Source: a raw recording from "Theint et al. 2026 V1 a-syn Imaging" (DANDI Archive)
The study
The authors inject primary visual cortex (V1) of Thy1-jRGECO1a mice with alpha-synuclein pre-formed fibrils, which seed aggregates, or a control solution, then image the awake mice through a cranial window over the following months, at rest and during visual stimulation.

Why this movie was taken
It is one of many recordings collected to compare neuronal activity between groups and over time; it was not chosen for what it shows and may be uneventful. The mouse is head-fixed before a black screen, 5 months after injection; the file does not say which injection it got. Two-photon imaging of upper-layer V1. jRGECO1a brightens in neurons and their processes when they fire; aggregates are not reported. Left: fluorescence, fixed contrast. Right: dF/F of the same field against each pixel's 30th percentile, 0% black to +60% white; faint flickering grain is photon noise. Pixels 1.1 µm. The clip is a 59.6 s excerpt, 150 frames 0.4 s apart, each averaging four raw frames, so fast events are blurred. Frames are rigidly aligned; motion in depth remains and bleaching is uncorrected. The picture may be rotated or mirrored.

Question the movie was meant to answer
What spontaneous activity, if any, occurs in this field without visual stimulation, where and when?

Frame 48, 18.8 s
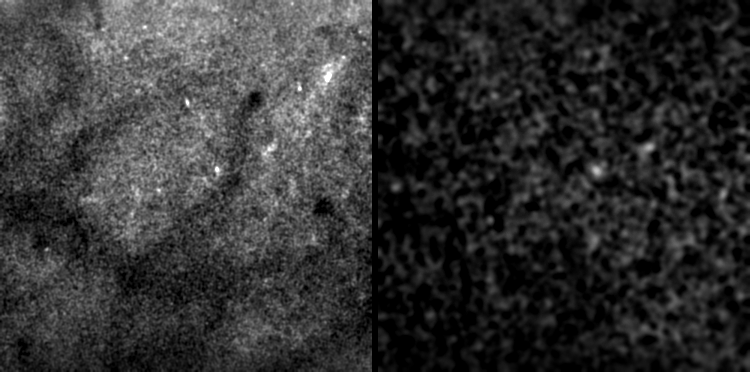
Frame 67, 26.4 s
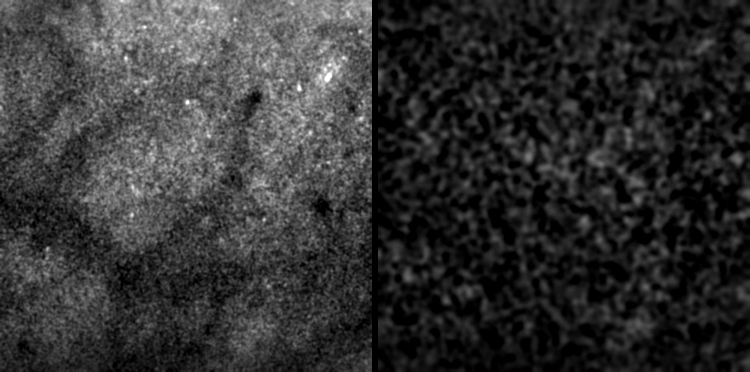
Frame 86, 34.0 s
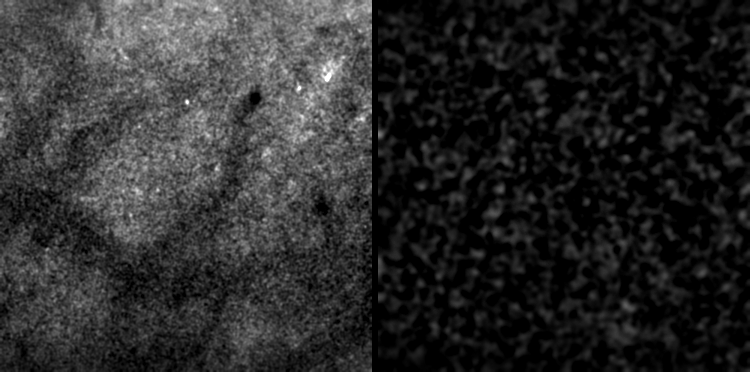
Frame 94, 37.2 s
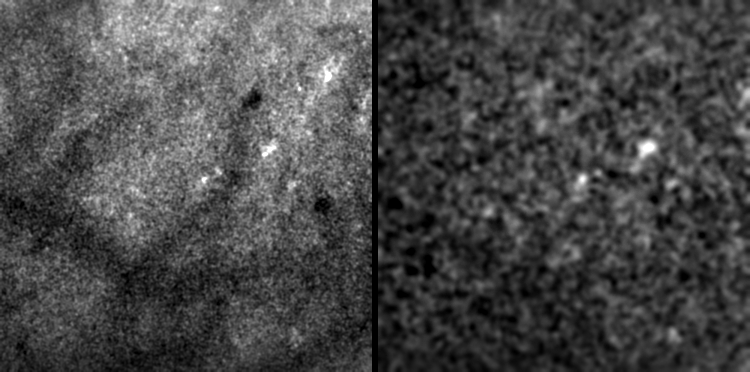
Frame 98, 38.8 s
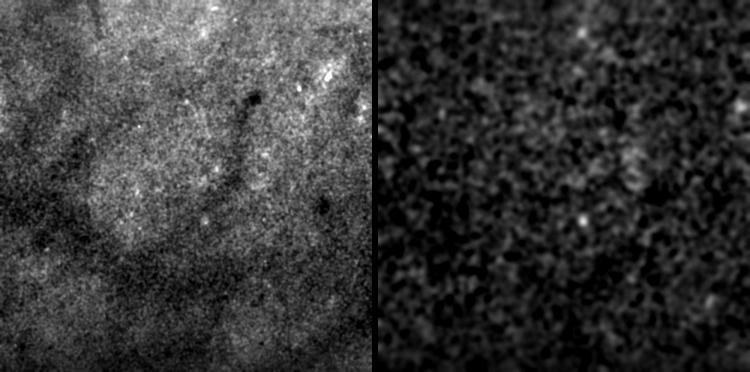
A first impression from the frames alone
Neuropil rises may recur about every 4-5 s, with skipped beats. The notes put neuropil peaks or rises at about 14.0-15.6, 19.2, 24.0, 28.4, 33.2 (small), 38.0, 47.2 and 52.0 s. Most successive gaps are about 4.2-4.8 s, and the 38.0 to 47.2 s gap is close to two such intervals. One central cell fires at 42.8 s, near the skipped time, while the neuropil is low. The notes called the waves loose and did not examine their timing. A slow clock could come from arousal fluctuations, thalamocortical state changes or slow vascular oscillation (inference). Against it: the peaks were chosen by eye, there is an extra peak at 45.6 s, none near 56.8 s, and 60 s holds few cycles. Breathing near the 2.5 Hz frame rate could alias to a slow beat, although averaging four raw frames suppresses most of it.

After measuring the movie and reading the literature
Brain glow rises irregularly, no proven beat
The faint, field-wide brightening in this awake mouse's visual cortex is real, but its seeming 4-5 second beat rests on one minute of one recording, gives conflicting test results and is not significant in the four other resting recordings.

The decisive test, the full recording at the raw frame rate with pupil or face video, cannot be run here. What follows rests on 59.6 s.

The brightenings are real. All 8 rises the reader listed match a peak in the field-mean trace within 0.4 s, although the list omits some peaks. They are about 1.4 s wide, 2-19% high and common to all four quadrants. They are not made by a few bright cells. Local sites are near 9 of 12 peaks and 4 of 13 troughs; with a threshold scaled to each frame's noise this falls to 8 of 12 and 5 of 13. So sites tend to fire on rises, but the link is moderate.

The beat is unproven, and the tests disagree. For it: a 0.217 Hz peak (AR(1), p=0.026), a Rayleigh search (p=0.026) and a grid fit hitting 9 of 14 slots (p=0.013-0.040). These were chosen after seeing the clip and are uncorrected for number. Against it: 6 of 11 gaps are 4.0-5.2 s, gaps are no more regular than surrogates (p=0.29), autocorrelation has no bump, the preferred AR(2) background gives p=0.69, and 0.13 Hz dominates the second half.

Other movies do not settle it. None of 4 spontaneous movies is significant, and only 12 of their 90 gaps are 4.0-5.2 s. Three other mice have small maxima at 0.21-0.23 Hz; the same mouse's second clip does not. The method finds the 4 s stimulus cycle in the one gratings movie, but it would miss most rhythms holding a fifth of the variance or less.

Could processing produce it? Averaging four frames and rigid alignment cannot create whole-field rises, since the sums use the fluorescence panel. A fast rhythm aliased at the 10 Hz raw rate, such as heartbeat, would survive averaging and could appear as a slow beat; this is untested. Excerpting 60 s from 300 s leaves few cycles and can make irregular peaks look regular. Depth motion and blood volume remain possible contributors: residual vertical shift (r=-0.57), image similarity (r=0.63) and vessel contrast (r=-0.61) all follow the slow band.

Coherent neuropil modulation in mouse V1 is known (PMC5519560). Only the beat would be new, and it is not established. The source paper was not read. Injection type is unknown, so nothing here bears on synuclein. Irregular fluctuation is the best reading, at about 70%.

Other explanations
1. Weak quasi-periodic 0.2 Hz state rhythm, about 12%. For: Rayleigh and grid tests, and maxima at 0.21-0.23 Hz in 3 of 3 other mice. Against: 0 of 4 other movies significant, different peaks in the same mouse's second clip, tests above.
2. Vascular oscillation adding to the trace, about 8%. For: dark-structure contrast falls as the field brightens (band r=-0.61, p=0.03; also negative in 3 of 4 other movies); vasomotion is put at 0.05-0.25 Hz. Against: neuropil brightening beside a dark vessel gives the same change. Vessel diameter was not measured.
3. Depth motion as main cause, about 6%. For: residual vertical shift follows the band signal (r=-0.57), and similarity to the mean image does too (band r=0.63). Against: shift SD is only 0.08-0.17 px. Depth motion itself cannot be measured from one plane, so a contribution is not excluded.
4. Gain or aliasing, about 4%. For: one component holds 90% of band variance; static structure scales with the field (band slope 1.00) and lower gain in dark pixels could be an offset. Against: the remaining 10% repeats between interleaved pixel sets (r=0.83), and there is no row or column banding.

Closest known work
NEAREST: PMC5519560 (passages opened). Same: mouse V1 layer 2/3 neuropil has stimulus-independent modulations coherent over at least 200 µm and dependent on brain state. Differs: measured around gratings, and no 4-5 s rhythm in the passages read. Left as new: only the beat, which is not established.
PMC11093384 (passages opened): mouse visual thalamus spiking couples to pupil dynamics over 0.001-1 Hz, a range that contains 0.2 Hz. Differs: thalamic spikes, many timescales.
PMC6458908 (passages opened): population rate coherent with pupil area at or below 0.1 Hz. Differs: mainly prefrontal spiking, slower.
PMC4922613 (passages opened): global haemodynamic fluctuations in awake mouse visual cortex correlate with pupil. Differs: blood signal.
PMC12361817 (passages opened): intermittent vasomotion at 0.05-0.25 Hz in awake mice. Differs: blood flow.
PMC13326863 (passages opened): spontaneous whisking with pupil dilation modulates auditory cortex. Differs: area, no periodicity in the passages read.
PMC8643497 (passages opened): more spontaneous activity and whisking-linked synchrony after striatal synuclein seeding. Differs: somatosensory cells, neuropil corrected for.

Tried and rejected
Phase-randomised surrogates, proposed by the first reader, keep the spectrum and cannot test a spectral peak, so AR surrogates were used. A shared 0.22 Hz across mice depended on including the movie that suggested it. Row and column phase shows no mains or scan banding. A left-right lag of about 0.4 s in phase profiles was 0.12 s by cross-correlation, so no travelling wave is claimed. Derivative skew (-0.40) does not show a fast-rise, slow-decay shape. Static-granule gain was too noisy to use. Site presence does not separate peaks from troughs in the three other mice, where nearly every frame group has a site.

